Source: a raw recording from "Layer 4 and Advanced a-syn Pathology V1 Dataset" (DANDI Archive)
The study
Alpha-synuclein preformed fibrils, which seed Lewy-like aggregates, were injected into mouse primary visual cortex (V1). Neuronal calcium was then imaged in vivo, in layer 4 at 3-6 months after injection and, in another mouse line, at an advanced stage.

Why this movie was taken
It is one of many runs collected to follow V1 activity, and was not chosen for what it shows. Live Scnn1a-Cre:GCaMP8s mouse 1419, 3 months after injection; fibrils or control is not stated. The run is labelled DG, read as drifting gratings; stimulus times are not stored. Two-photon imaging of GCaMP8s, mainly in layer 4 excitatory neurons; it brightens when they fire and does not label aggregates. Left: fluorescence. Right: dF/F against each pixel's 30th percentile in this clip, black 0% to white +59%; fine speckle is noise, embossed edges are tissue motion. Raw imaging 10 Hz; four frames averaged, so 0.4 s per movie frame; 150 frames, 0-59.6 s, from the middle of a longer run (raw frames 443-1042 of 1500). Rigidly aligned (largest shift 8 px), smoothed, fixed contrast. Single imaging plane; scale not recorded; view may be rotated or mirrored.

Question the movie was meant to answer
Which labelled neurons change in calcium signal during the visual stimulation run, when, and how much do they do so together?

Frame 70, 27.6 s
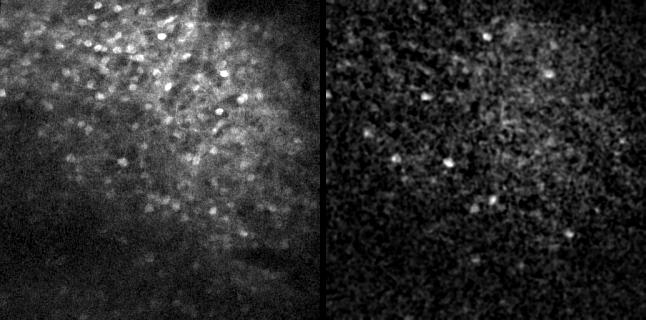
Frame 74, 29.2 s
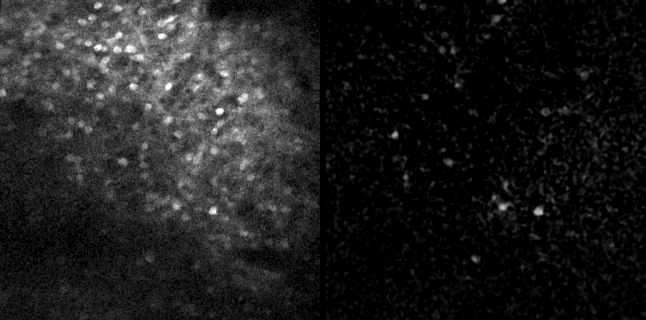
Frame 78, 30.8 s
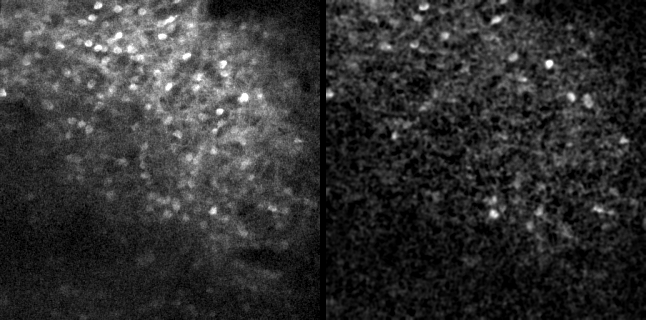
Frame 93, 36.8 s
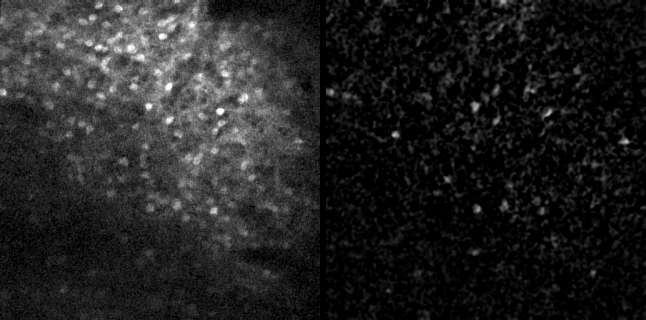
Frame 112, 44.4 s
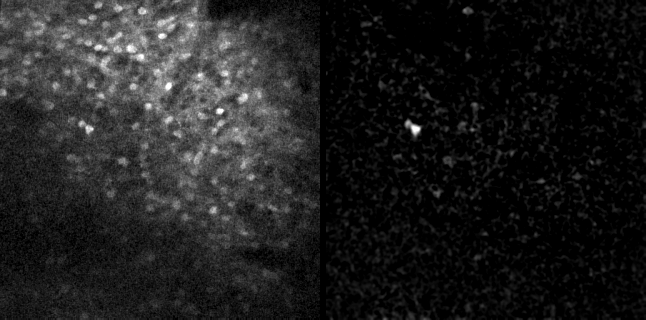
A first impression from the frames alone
The recurring ensemble changes membership around 30-36 s. The inner-margin soma returns strongly near most beats up to about 28 s (for example 8.4, 12.4, 20.4 and 27.6 s), then appears only weakly at 32.0, 44.0 and 48.4 s. Over the same period other somata with no clear rise in the earlier displayed frames become repeat responders. A mid-band soma recurs at 35.6, 37.2, 38.8, 50.8, 54.4 and 55.6 s. Two lower-margin neighbours recur from 34.0 s. The rhythm continues while the carriers swap. Adaptation, a change in arousal, or a different stimulus block could each do this. So could a lasting small axial shift after the movement at 34.4-36.0 s, although the lower-margin pair is already up at 34.0 s.

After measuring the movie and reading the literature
Apparent neuron swap coincides with an image shift
Halfway through one clip, one mouse visual-cortex neuron fades while three others become more active, but the resting picture of the tissue changes at the same moment, so a slight movement of the imaging plane in depth may explain much of the swap and a real change of responding cells is not established.

What was missing comes first: no z-stack, second colour, pupil, running or stimulus log exists here, and the one independent depth template did not correlate with the change. Cause is therefore untested; only coincidence is seen.

The described swap is partly there. In four named somata of one clip, all four change in the stated direction: the inner soma fades after about 28-32 s and three others become more active. But lower B was already active at 7.6 and 22.8 s, and the mid-band cell is not clearly locked to the 4 s beat afterwards (4.02 against 4.01 at other periods). So 'the rhythm changes its carriers' reduces to one fading cell and two newly active cells, only one of which, lower A, clearly gains the beat.

The same four cells also change resting contrast, to 0.60, 1.64, 1.67 and 1.52 of the earlier value, all outside the 5-95% range of 98 somata. This meets the first reader's refutation criterion, although tonic calcium could do it too. Quiet tissue changes at frame 82, before the movement at 34.4-36.0 s, even with the four cells' surroundings left out (0.45). Among 48 quiet somata, 17 dim and 4 brighten by over 10%, against 0 and 2 in the earlier interval. Lateral shifts are at most 0.25 px. I infer a small axial shift as the main cause, at about 0.55.

Much speaks against certainty. The predicted direction holds in 26 of 48 quiet somata, about chance, and in 3 of 4 named cells. Comparable quiet-tissue steps occur in two of three other mice, though in neither other run of this mouse. The comparison of stable and unstable cells is uninformative (0 of 6 against 4 of 22, p=0.55). Mid and lower A transients grow more than their baselines, and the quiet-tissue signal partly relaxes while the cells stay changed. Real activity change, perhaps linked to movement, is likely to contribute and has about 0.3 as the main cause.

The display could produce part of this: each pixel is scaled to its own whole-clip 30th percentile, and only 60 of 150 s are shown.

The nearest opened paper, PMC7318612, reports opposite-sign brightness changes from axial motion in V1 boutons, and says somata are less affected. PMC9481246 covers behaviour-linked change. The record reports no result and no source paper was found. The injection group is unknown, so nothing here bears on alpha-synuclein.

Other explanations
1. Real redistribution of activity, e.g. arousal or running (about 0.3 as main cause; a contributor is likely). For: (e) and (h) above; movement clusters at 34.4-36 s and about 54.8-58.8 s (edge padding). Against: silent tissue and resting contrast step together at frame 82. Untestable without pupil or running logs.
2. Different stimulus block (about 0.08). Stimulus order not stored, so untestable; does not by itself predict a step in quiet tissue.
3. Adaptation or facilitation (about 0.03). Against: abrupt, opposite signs, baseline step.
4. Lateral misregistration or motion blur (about 0.04). Displacement at most 0.25 px; blur terms explain little. Blur could add to the common dimming (median ratio 0.951 in quiet somata) but would not brighten three cells.
5. Repeated frames or bleaching: no duplicates (minimum frame difference 6.9); bleaching cannot brighten three cells.

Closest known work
Nearest: PMC7318612 (opened passages). Same: in awake mouse V1, axial shifts of a few microns make some ROIs brighter and others dimmer. Differs: synaptic boutons, vessel marker giving z directly; its authors say somata of about 10 um change relatively little, which counts against a somatic version. Nothing is left as new on the artefact reading.
PMC9481246 (opened passages): behavioural state changes V1 population responses to repeats within a session; nearest for the biological rival; Neuropixels with behaviour recorded. Left over: only an unexplained 30-s timescale switch in four cells of one clip.
PMC8397766 (opened passages): grating responses largely stable over weeks (about 73% static events). PMC8643497 (opened passages): fibril-seeded mice, somatosensory layer 2/3 hyperactivity and synchrony; different area and timescale. PMC11015011 (abstract only): onsemble/offsemble neurons in visual cortex; not a switch in time.

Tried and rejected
Claims withdrawn after rechecking: that stable-baseline cells exclude real change (Fisher p=0.55); that the transient-baseline correlation supports a plane shift (0.73 in a run without a lasting step); that the silent step is special to this movie (0.46 and 0.60 in two other mice). Independent depth template: failed. Whole-image correlation between halves 0.98: too blunt. Run-midpoint block change: 30.7 s in this clip is near the split, but other runs do not split at their midpoints (inference from a check and the record). Splits at frames 81-82 in three movies: partly centre bias of the statistic; a shared processing cause was not found but not fully excluded. Mid's earlier beat range, 9.3, is near the quiet-soma median 8.6, so its earlier activity cannot be measured well. One script failed on syntax (31) and one on an argument (8); both rerun.
Processing: the right panel is scaled to each pixel's whole-clip 30th percentile, so a baseline step shows there as altered activity. Averaging four frames before rigid alignment can blur movement. The excerpt covers 60 of 150 s, so earlier or later recurrence of the 'new' cells is unknown. My traces came from the 8-bit left panel after undoing gamma; bright pixels may clip.

